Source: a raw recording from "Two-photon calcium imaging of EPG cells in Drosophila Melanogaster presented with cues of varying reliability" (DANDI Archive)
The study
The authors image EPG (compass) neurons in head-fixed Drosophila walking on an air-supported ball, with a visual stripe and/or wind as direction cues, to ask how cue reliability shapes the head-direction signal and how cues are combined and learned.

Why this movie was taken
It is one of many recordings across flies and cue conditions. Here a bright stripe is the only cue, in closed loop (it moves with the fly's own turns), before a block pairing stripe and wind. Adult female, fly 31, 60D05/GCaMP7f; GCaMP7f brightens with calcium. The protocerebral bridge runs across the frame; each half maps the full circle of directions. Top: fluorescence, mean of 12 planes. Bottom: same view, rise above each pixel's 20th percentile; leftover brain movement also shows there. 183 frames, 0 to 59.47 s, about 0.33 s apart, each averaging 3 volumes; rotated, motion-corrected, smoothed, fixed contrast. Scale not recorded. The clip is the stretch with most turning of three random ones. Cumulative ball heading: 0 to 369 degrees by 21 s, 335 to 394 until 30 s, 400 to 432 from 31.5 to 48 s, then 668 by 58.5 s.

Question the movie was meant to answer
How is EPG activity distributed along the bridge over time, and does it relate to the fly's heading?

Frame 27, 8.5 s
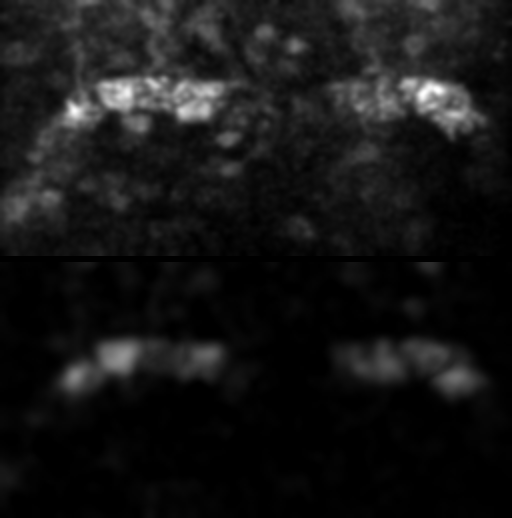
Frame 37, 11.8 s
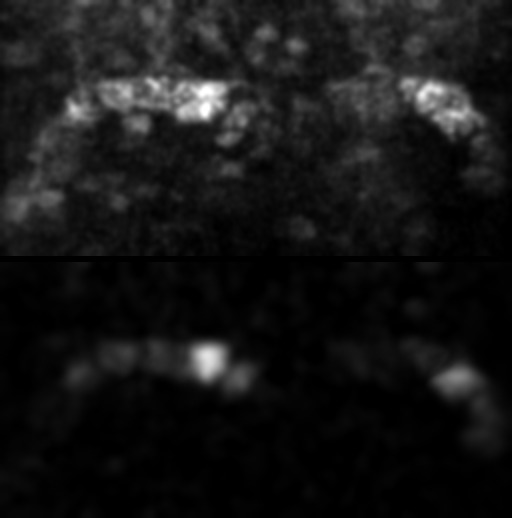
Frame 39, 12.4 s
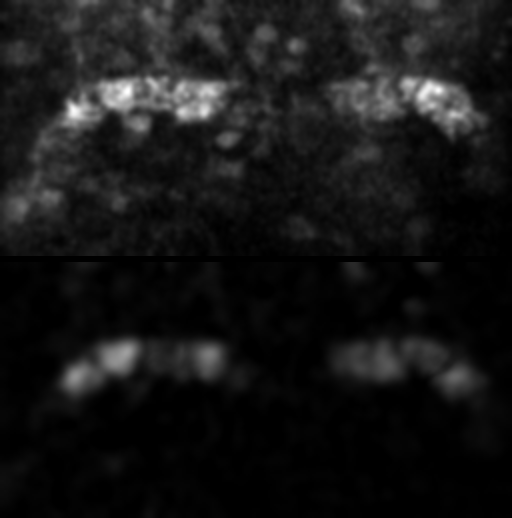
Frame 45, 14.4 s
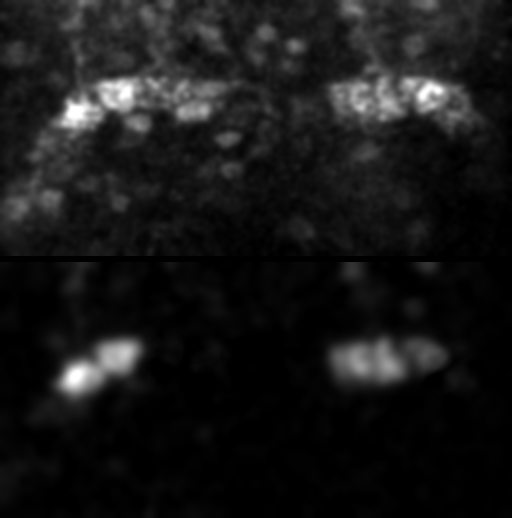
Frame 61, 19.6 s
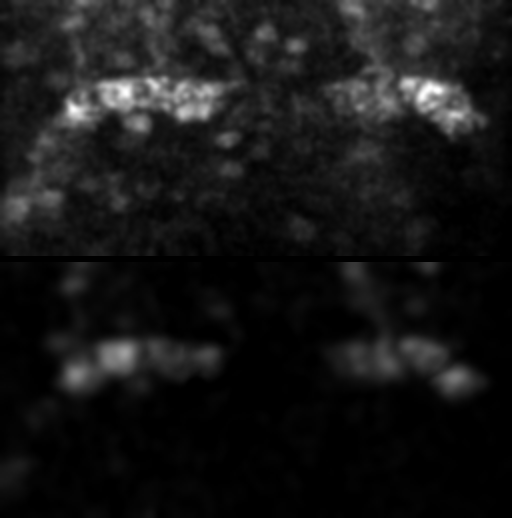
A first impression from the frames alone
The compass returns to the same bridge site at headings up to nearly opposite each other. Seen: EPG calcium concentrates in the same medial glomerulus, with the matching lateral end of the other half, at about 4.9, 11.8, 21.9 and 25.5 s, and again from 32 s. Ball heading from the notes is about 85 to 90 degrees at 4.9 s, 159 at 12.0 s, 345 at 22.5 s and 335 at 25.5 s, so two of the visits are about 175 degrees apart. Known: a bump anchored to one closed-loop stripe should keep a fixed offset to heading. Inference: the bump is being reset to a home position that neither the stripe nor integrated turning specifies. It could be an intrinsic weak spot of the ring, a mapping learned to another cue, or a stripe that captures the bump only at some positions. A ball-to-stripe gain other than one, or mistracked ball yaw, would also produce it.

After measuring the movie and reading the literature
Fly compass loses its fixed alignment, cause unresolved
In one minute-long recording of one fly watching a stripe, compass activity came back to the same brain site while its alignment with the fly's measured heading slipped by most of a turn, but the long visits were not at opposite headings and neither a home spot nor a return to the stripe is shown.

The tests that would decide the cause could not be run: the stripe log, heading on every volume, and this fly's dark and wind-only blocks are not available. What follows concerns one clip of one fly.

A compass bump anchored to one stripe should keep a constant angle to it. The first reader saw the bump return to one bridge site at headings up to nearly opposite and proposed a home position.

The return is real: 7 of 7 frames checked match the later 32-48 s profile at 0.96-0.99, with sub-pixel residual movement. 'Nearly opposite' is not secure. It needs a two-frame visit at 11.4-11.8 s, inside a swing whose heading is sampled only every 1.5 s. Of four longer visits, three lie at 41-129 degrees and one at 335-361.

The slip is also seen. Offset sits near +19 degrees at 3-15 s, winds by about 250 degrees by 22.5 s while ball heading rises, rests near -90, and later lies within about 25 degrees of zero. In my first draft I read this as loss and recovery of stripe anchoring. Checking it weakened that. With four stretches, some pair agrees within 25 degrees by chance 62% of the time; the fly hardly turned during one long stretch; and the anchoring gain shrinks to 1.3-3.7 AIC without 31.5-48 s. The anchoring test also passed only one of four tests on fly 39, which visibly tracks heading.

A home-site pull fares better within this clip. It gains 10-12 AIC over turn integration (P 0.001-0.005), survives all six phase estimates and all six segment removals, and is rarely faked by simulated anchoring. Against it, it appears in 0 of 5 other clips, including the same fly's, where the bump visits the whole ring; the tests were post hoc on 39 steps; and removing the one big slip halves it. The same-fly clip is an imperfect control, since wind was added. Both terms together fit best. Ball-tracking error could contribute, though ball yaw also drives the stripe.

Processing: averaging planes and volumes can blend positions in fast swings, and the clip was chosen for most turning among three, which favours finding slips. Neither makes multi-second visits.

The source paper reports that offset stability differs among flies given the same cue; drift without effective cues is established; and stereotyped bump orientations were looked for in darkness and not seen. I rate this as an ordinary offset slip of a known kind, cause unresolved. What is left as new is only a possible preferred site in this clip, at low probability.

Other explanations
1. Home site on the ring, about 20%. For: pull to one phase gains AIC 12.3 and 9.9 over turn integration (P 0.001 and 0.005), stays positive in all 6 phase estimates (9.7-12.3) and all 6 leave-a-segment-out runs (3.7-15.5), beats anchoring alone by 7.3 and 2.8, and an anchoring simulation rarely fakes it (P 0.003-0.005). Against: 0 of 5 other clips, including the same fly; post hoc on 39 steps; weakest when 15-22 s is dropped (6.0, 3.7), so one slip carries much of it. A home-only simulation does not readily fake the anchoring gain either (P 0.042, 0.016), and both terms together fit best (AIC 257.3 and 240.8), so a mixture is possible. Flies in darkness showed no stereotyped orientations in another study.
2. Mis-tracked ball yaw or under-sampled heading, about 20%. For: the large slips have the sign of bump motion lagging positive turning; 1.5 s sampling can hide an out-and-back turn at 11.4 s. Against: ball yaw also drives the stripe, so yaw bias alone would rotate the stripe and an anchored bump should follow.
3. Stripe effective only at some azimuths (a top-row panel is missing on the right) or a mapping learned to another cue, about 7%; not testable here.
4. Wrong closed-loop gain, about 3%; the methods say ball yaw drives the cue and place inverted gain in another experiment, but do not state gain for this block.
5. Imaging or averaging. Dim middle glomeruli bias absolute phase, and averaging 3 volumes and 12 planes can blend positions during fast swings. Neither makes multi-second visits or a 250 deg winding.

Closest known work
Nearest: PMC12321575 (opened): same data and protocol, offset variability and individual differences as averages; left over are the single slip and its place on the bridge.
PMC11537979 (opened): asks whether the fly bump drifts to stereotyped orientations; none apparent in darkness. Same question as the home reading, opposite result; ellipsoid body, no stripe.
PMC12724720 (opened): bump-cue offset consistent with a cue, variable in darkness, recalled after minutes in most flies while a few remap; less octopamine makes tracking poor. Same kind of loss, different time scale and manipulation.
PMC5440168 (opened): bump tracks turns in darkness with drift and larger low-frequency shifts; no home site in passages read.
PMC5328262 (search abstract only): model of offset between compass and visual features.

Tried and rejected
Drift or clipping: rejected. Reversed bump-heading sign: sum and difference give similar R in this clip (0.60 vs 0.55), but the sum wins in both fly 39 clips and the same-fly clip. Pure turn integration: disfavoured in the main clip, with post hoc tests uncorrected for the several models tried. First period of 285 px replaced by about 310 px, and results hold at plus or minus 5%. My claim of recovered alignment: not supported once chance agreement and segment removal were tested. Searches for a preferred bump position found theory and the negative test in darkness.

